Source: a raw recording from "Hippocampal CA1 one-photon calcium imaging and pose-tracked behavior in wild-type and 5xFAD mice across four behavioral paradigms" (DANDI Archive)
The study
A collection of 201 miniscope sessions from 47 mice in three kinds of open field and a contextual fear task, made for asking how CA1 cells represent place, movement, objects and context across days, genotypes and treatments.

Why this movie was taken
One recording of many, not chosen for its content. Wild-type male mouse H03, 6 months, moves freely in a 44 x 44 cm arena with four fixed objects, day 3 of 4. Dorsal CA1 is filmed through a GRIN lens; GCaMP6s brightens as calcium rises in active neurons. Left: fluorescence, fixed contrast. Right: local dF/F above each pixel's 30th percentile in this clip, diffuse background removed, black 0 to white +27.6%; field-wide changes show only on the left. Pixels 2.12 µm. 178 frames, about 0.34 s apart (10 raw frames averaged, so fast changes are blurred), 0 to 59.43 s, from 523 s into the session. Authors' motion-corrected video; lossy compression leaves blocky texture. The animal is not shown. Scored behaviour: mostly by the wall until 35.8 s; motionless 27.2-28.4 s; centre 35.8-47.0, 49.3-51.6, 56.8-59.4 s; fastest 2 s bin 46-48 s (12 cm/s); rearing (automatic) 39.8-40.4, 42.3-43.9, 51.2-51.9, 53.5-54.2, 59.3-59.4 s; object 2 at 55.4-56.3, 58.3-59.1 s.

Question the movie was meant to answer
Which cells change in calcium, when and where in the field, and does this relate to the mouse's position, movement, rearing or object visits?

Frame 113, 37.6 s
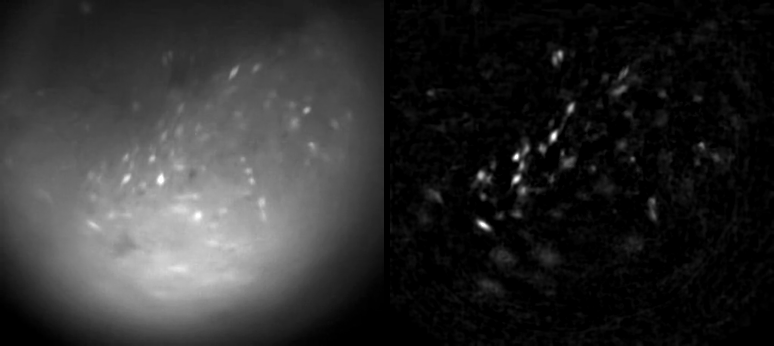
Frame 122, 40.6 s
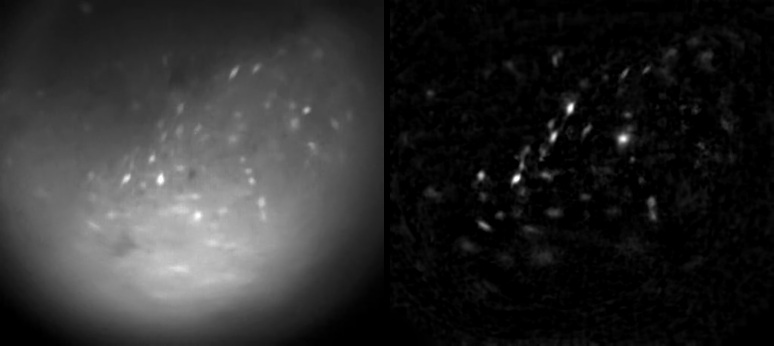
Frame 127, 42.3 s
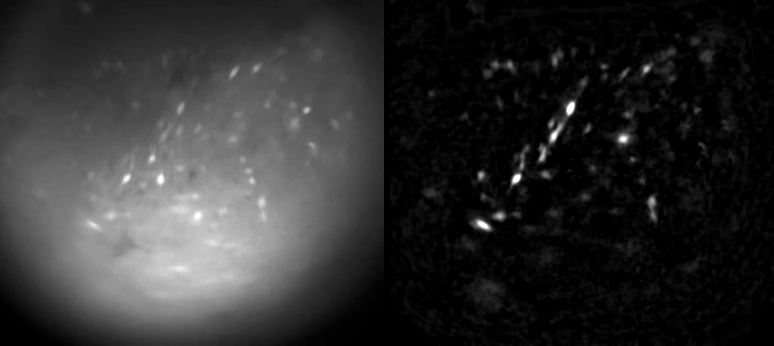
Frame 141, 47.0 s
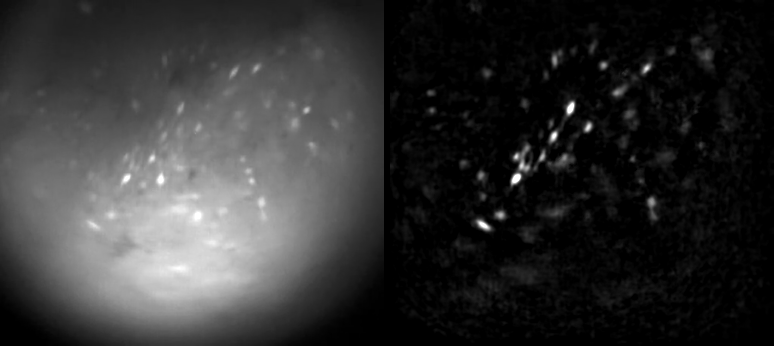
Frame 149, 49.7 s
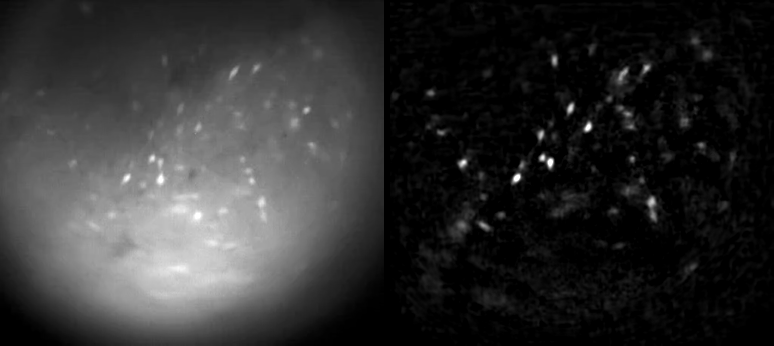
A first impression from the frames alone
Neurons switch to sustained high calcium for over ten and over twenty seconds. Seen: the lower soma is not active early, rises from about 35 s and remains bright to the end across zone changes, rears and both object visits. The upper one joins at about 46 s and also stays. Both are compact, lie among cells that turn over within seconds, and are bright in raw fluorescence. Known: GCaMP6s after one burst should fall within seconds, as neighbours do here. Inference: firing is repeatedly renewed or calcium is not cleared; a persistent excitable state, a tonically active interneuron, a very broad place field or calcium overload are all possible. Staggered onsets about ten seconds apart argue against a single focal step.

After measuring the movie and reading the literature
Two brain cells stay brighter after mouse moves
Two hippocampal cells stay brighter until the clip ends, about 13 and 23 seconds later, having risen in steps around a change across many cells as the mouse began moving and entered the centre; this looks like ordinary ongoing activity, but the cause is untested.

What cannot be tested here comes first. The clip ends before either plateau does, frames are averages of ten, tracked position is absent, and only one behavioural transition is seen. Cause and mechanism are therefore inferred.

Seen in 2 of 2 named cells: the lower goes from 48 to 90 units above its surround and the upper from 18 to 52, crossing half-maximum once, at 36.9 and 46.4 s. Noise is below one unit. The lower is not silent early, and both rise in steps with partial decays; the lower loses 37% of its excess after its peak. Similar plateaus of at least 10 s occur in 15 of 80 well-measured spots here and in 4 of 5 other movies, including a nearly motionless mouse. On day 1 the same two cells rise and fall, with no sustained switch.

Across 130 spots, population activity divides at 34.3 s, more strongly than shuffles and still so without these two cells, as the mouse speeds up and then enters the centre. The lower cell shares this step (r=0.90, p=0.01). The upper's link is not significant (r=0.68, p=0.20), and after 38 s neither follows the others closely (0.35 and -0.02). Speed history correlates with both, but the test is coarse, and only one of three control spots is free of clipping.

Do bursts renew the level? Deconvolution finds drive in every one of 12 late one-second bins in both cells. Ongoing drive is supported under the assumed 1.5-5 s decay; separate bursts are not resolved, so tonic or persistent firing remains possible.

Could processing produce it? The rise is in the left-panel intensity, so the right panel's percentile baseline did not create it. Clipping flattens the lower cell's top. Ten-frame averaging (0.34 s) cannot make a 13-s plateau but hides bursts. Excerpting decides the apparent persistence. One-photon projection can mix overlapping cells; the lower's added light matches its own shape, the upper is untestable. Focus is unlikely but not excluded: 11 amplitude-stable spots keep their width (ratio 1.008), yet 8 of 25 fitted spots narrowed and 3 widened.

The likeliest account is ordinary ongoing activity after a change of state or place. Movement-linked calcium in hippocampus (PMC6435325) and movement and centre effects in CA1 (PMC9744181) are published. What is left is one clip's example of two long plateaus. Persistent firing (in slices, PMC10062487) is not required; overload is very unlikely.

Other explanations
1. Tonically active interneuron (about 15%, counted inside the 70% above). For: CAG promoter is not neuron-specific (record; cell-type inference is mine); lower cell bright on both days; continuous drive. Against: no marker; upper cell has a low baseline.
2. Intrinsic persistent firing or bistability (about 12%). For: no return within the clip; drive in 12 of 12 bins; weak tie of the upper cell to the population. Against: stepped rise, partial decay, and no sustained switch on day 1 in 0 of 2 cells.
3. Axial focus or tissue shift at movement onset (about 10%). For: field-wide timing; global sharpness rises; of 25 unclipped fitted spots 8 became more than 5% narrower and only 3 wider, and 9 gained over 30% in amplitude while 1 lost over 30%, a direction a focus gain would give but activity changes also would. Against: median width ratio 0.999; 11 amplitude-stable spots, width ratio 1.008; one dark spot keeps contrast -17.7 to -18.4%; lower soma width 2.71-2.75 while it doubles; lateral shift at most about 0.14 px; upper's main rise comes 11 s after the switch.
4. Overlapping neighbour or bleed-through (about 4%). Lower increment matches its early centroid; not testable for upper, whose early image is too dim.
5. Calcium overload or dying cell (about 2%): both fall partly, keep shape where measured, and are present on days 1 and 3 (day 2 and 4 not seen).
6. Processing (about 2% for the rise itself): see full report.

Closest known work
Nearest: PMC6435325 (opened): GCaMP6 endoscopic imaging of hippocampus in freely behaving mice; calcium event rates are higher in running above 3 cm/s than in quiet wakefulness, and event bursts are mostly movement-associated. Same: state-linked rise in calcium activity. Differs: linear track plus LFP, no single-cell plateau in the passages read, and no consistent relation to speed was detected there. Left as new: only that 2 named cells stay raised for at least 13 and 23 s in one clip.

PMC9744181 (opened): miniscope dorsal CA1, novel open field; 88% of wild-type cells mobility-sensitive by calcium amplitude; nonanticipatory neurons tended to rise during centre stays of at least 5 s. Same: movement and centre effects. Differs: group ratios, not 10-20 s plateaus.

PMC10062487 (opened): persistent firing of rat CA1 cells in slices with a cholinergic agonist; resembles rival 2, but in vitro and stimulus-triggered.

PMC12483510 (opened): calcium dynamics at place-field formation, head-fixed VR, GCaMP6s; abrupt onsets, but lap-based.

PMC8775446 (opened): CA1 imaging in freely exploring mice; overlapping events fitted with fast rise and slow decay, a method for decomposing such plateaus.

PMC6428725 (opened): dendritic calcium of CA1 oriens/alveus interneurons depends on locomotion; relevant to rival 1 only.

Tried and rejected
Phase correlation failed on an unsupported keyword; redone. Global sharpness as focus monitor: confounded by active cells, replaced by spot widths and dark-spot contrast. Local patch registration: shifts up to 1.8 px in dim or activity-changing patches, not reliable enough to prove or exclude warping. Looser ROI rule (22 quiet plateaus here; 9, 0, 4, 10, 23 elsewhere) replaced by the strict rule. Withdrawn from my first draft: that speed predicts both cells "but not static control spots" (two controls are clipped and one is strongly negative), that both cells follow the common component (upper p=0.20), and that renewal by repeated bursts is established (continuous drive fits equally). Also not run: tracked position, unaveraged frames, rest of session, days 2 and 4.

